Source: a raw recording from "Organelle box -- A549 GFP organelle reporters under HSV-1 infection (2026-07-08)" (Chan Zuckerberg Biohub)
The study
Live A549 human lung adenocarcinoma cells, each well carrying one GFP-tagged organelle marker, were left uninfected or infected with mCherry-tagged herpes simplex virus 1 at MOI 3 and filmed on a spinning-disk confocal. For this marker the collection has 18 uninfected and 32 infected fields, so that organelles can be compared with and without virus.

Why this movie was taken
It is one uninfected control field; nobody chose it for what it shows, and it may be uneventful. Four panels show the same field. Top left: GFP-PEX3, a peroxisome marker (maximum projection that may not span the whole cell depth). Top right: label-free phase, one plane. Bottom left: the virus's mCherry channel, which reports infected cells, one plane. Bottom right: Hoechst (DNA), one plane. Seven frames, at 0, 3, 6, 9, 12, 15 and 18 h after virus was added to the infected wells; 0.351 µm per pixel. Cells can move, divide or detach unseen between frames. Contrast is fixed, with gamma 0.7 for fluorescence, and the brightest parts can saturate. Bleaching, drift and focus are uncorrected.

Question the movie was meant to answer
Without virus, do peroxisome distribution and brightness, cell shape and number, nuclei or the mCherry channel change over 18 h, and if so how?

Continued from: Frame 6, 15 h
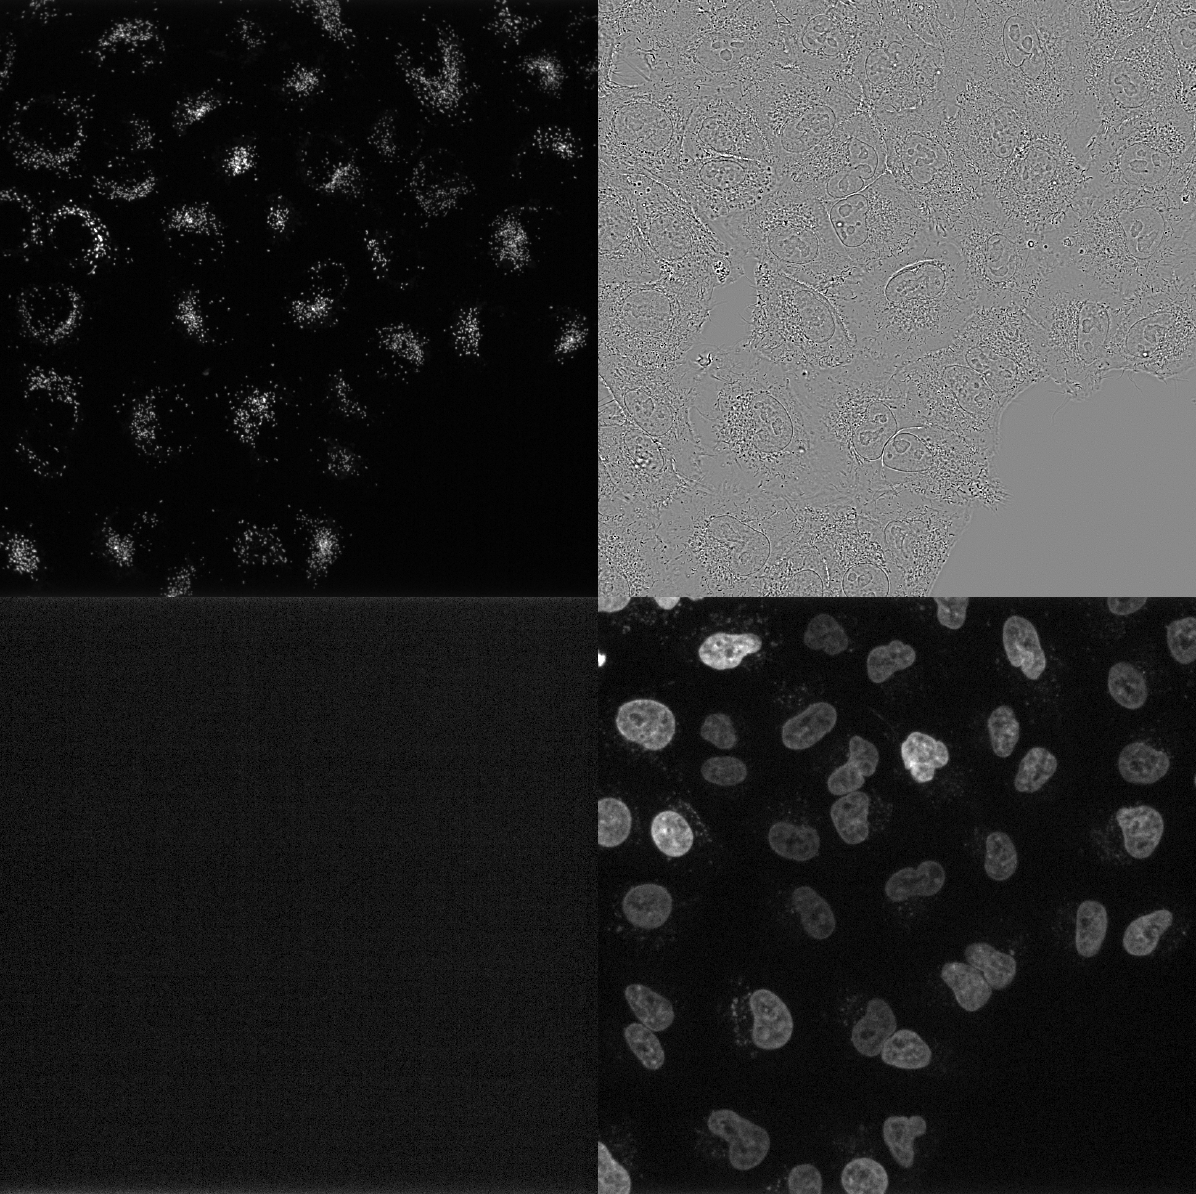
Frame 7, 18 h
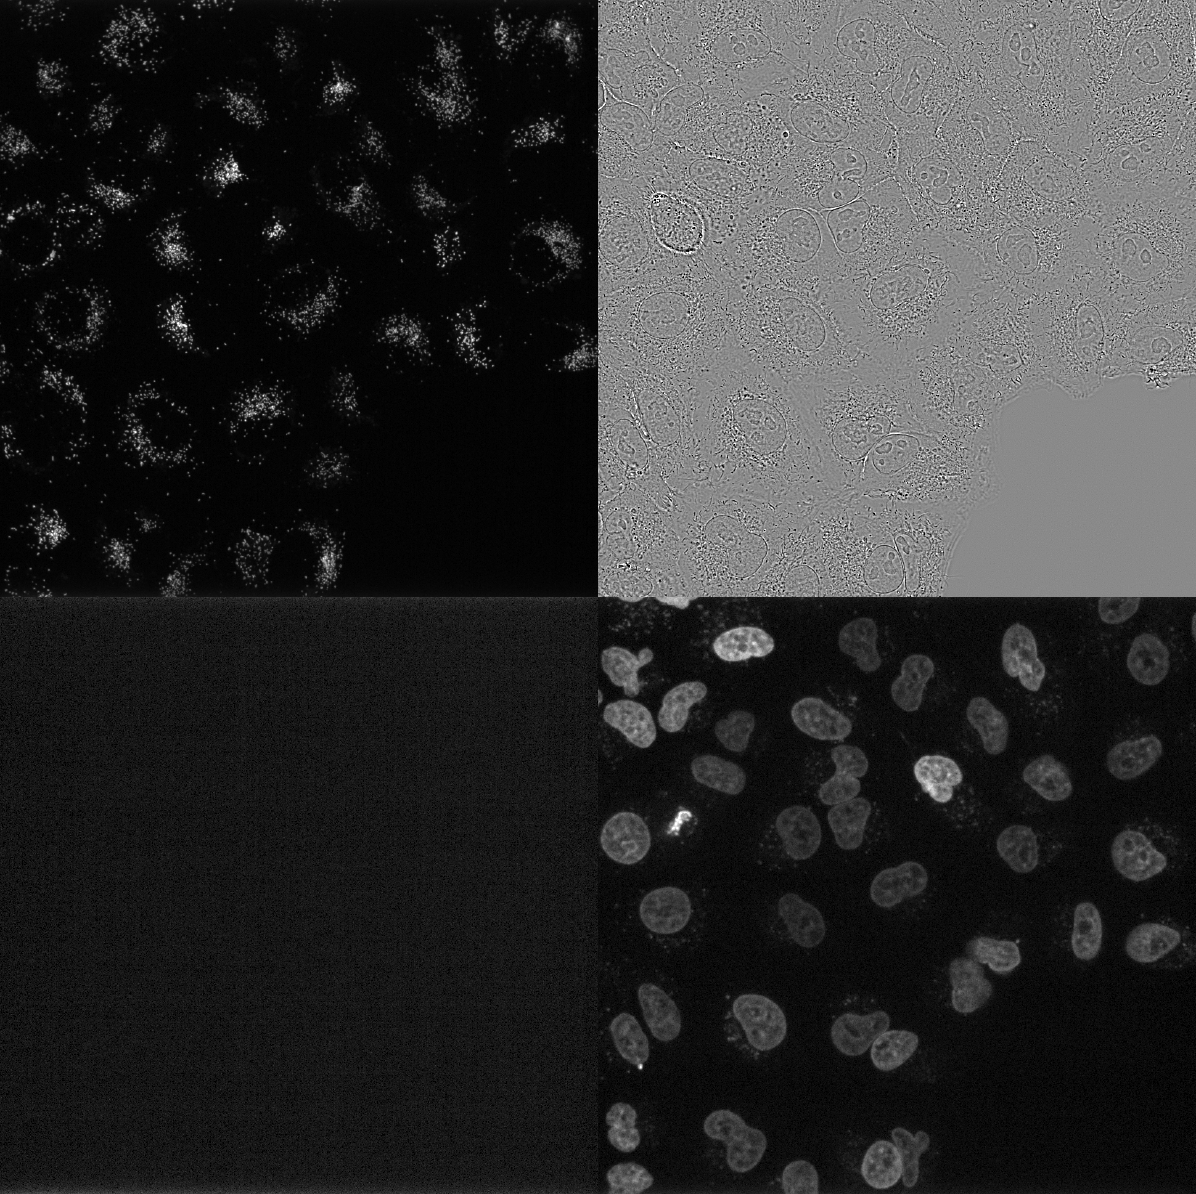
The cells are still proliferating at 18 h. At the left, a bright oval interphase nucleus has become a ragged, condensed chromatin mass inside a rounded cell, so this cell has entered mitosis. Its peroxisomes have loosened from a bright arc into scattered puncta, repeating the 9 h pattern. At the upper left, two smaller nuclei with separate peroxisome clusters replace one large nucleus, probably after an unseen division. A blebbed nucleus beside them may come from the compact chromatin at the left edge, perhaps after faulty segregation.

The upper-edge lobed nucleus keeps its bud and a faint thread remnant. Its probable sister has lost its 15 h tail and is a smooth oval, but it was about as smooth at 9 and 12 h with the bridge intact, so this rounding need not mean released tension.

Spreading cells have closed the left gap, but the lower-right margin has barely advanced. Over 18 h without virus, then, cover rises from nearly 60% to about 86% of the field and cells become crowded. Nuclei keep changing shape, and their typical Hoechst signal falls by about half. Peroxisomes stay punctate and mostly juxtanuclear, and PEX3 signal per area of cell layer ends where it began. mCherry stays at background.

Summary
Uninfected A549 cells migrate, divide and fill the open substrate, and their peroxisomes reorganise with the cell cycle. At 0 h the cells formed subconfluent groups, and most GFP-PEX3 puncta lay beside or around nuclei, probably because microtubules gather them there.

One upper-edge cell was condensed at 0 h and had two daughter nuclei by 3 h, joined by a DNA thread. A rounded central pair at 0 h was probably in telophase; by 3 h flat cells had replaced it, and an oval nucleus nearby had apparently divided too. The interval to 6 h was mainly migration. At 9 h three neighbouring cells on the right had rounded up with condensed chromatin, and their peroxisomes had scattered. By 12 h interphase nuclei occupied that area and most peroxisomes had regathered, as expected when interphase microtubules reform.

Further divisions were seen or inferred at 12 and 15 h, and a left-hand cell was in mitosis at 18 h, again with scattered peroxisomes. The DNA bridge probably broke between 12 and 15 h. By 18 h the cells had covered everything except the lower-right substrate.

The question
Largely answered for this field. Visible nuclei rise from about 27 at 0 h to the low or mid 40s at 18 h, and cover from nearly 60% to about 86%. Division contributes, but migration across the field edges does too. Cells become crowded, with rounding seen only around mitosis. Interphase nuclei stay textured but change shape. Their median Hoechst signal falls by about half, as in two other uninfected fields. Division dilutes the dye, but undivided nuclei such as the bridged sisters also dim, so dye loss or bleaching probably adds to it.

Peroxisomes stay punctate and mostly juxtanuclear, scattering reversibly in mitosis (9 to 12 h). PEX3 signal per area of cell layer shows no lasting trend (within about 15% of its start), while puncta increase with cell number and a typical punctum dims by about 15%, close to the other uninfected fields. Depth coverage may be incomplete. mCherry stays at background in every frame, whereas it rises strongly from 9 h in an infected field examined alongside. A few fields cannot show how variable uninfected wells are.

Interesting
1. A chromatin bridge persists for about nine hours (3 to 12 h) while the sister nuclei separate from about 20 to 56 µm. In other cells such bridges have a median lifetime near 10 h and need actomyosin force to break (PMC7347108). One nucleus stays lobed through 18 h; its sister is a smooth oval both before and after the probable rupture, so tension alone does not explain lobing. I am fairly sure of the bridge and less sure of the cause. Minute-scale imaging with a lamin marker, plus laser cutting of bridges, would test this.

2. Sister cells may inherit unequal peroxisome pools. The probable lower-right daughters differ about fivefold in PEX3 signal at 9 h and three- to fourfold through 18 h, and at 9 h they sum to roughly the parent's 6 h signal. This contrasts with the even sharing reported in other lines (PMC2633614). Confidence is moderate, because lineage and depth are uncertain. Tracked divisions with full-depth stacks would test it.

3. The right-central cell that divided after 12 h leaves two touching nuclei, one beside a dominant peroxisome cluster and the other beside a cluster about one third as bright, at both 15 and 18 h. Its metaphase peroxisomes were already biased to one side, so spindle position relative to the pool may set the share. Two separate clusters favour completed cytokinesis, but a binucleate cell is not excluded. Confidence is low to moderate. A membrane marker and faster imaging would test it.

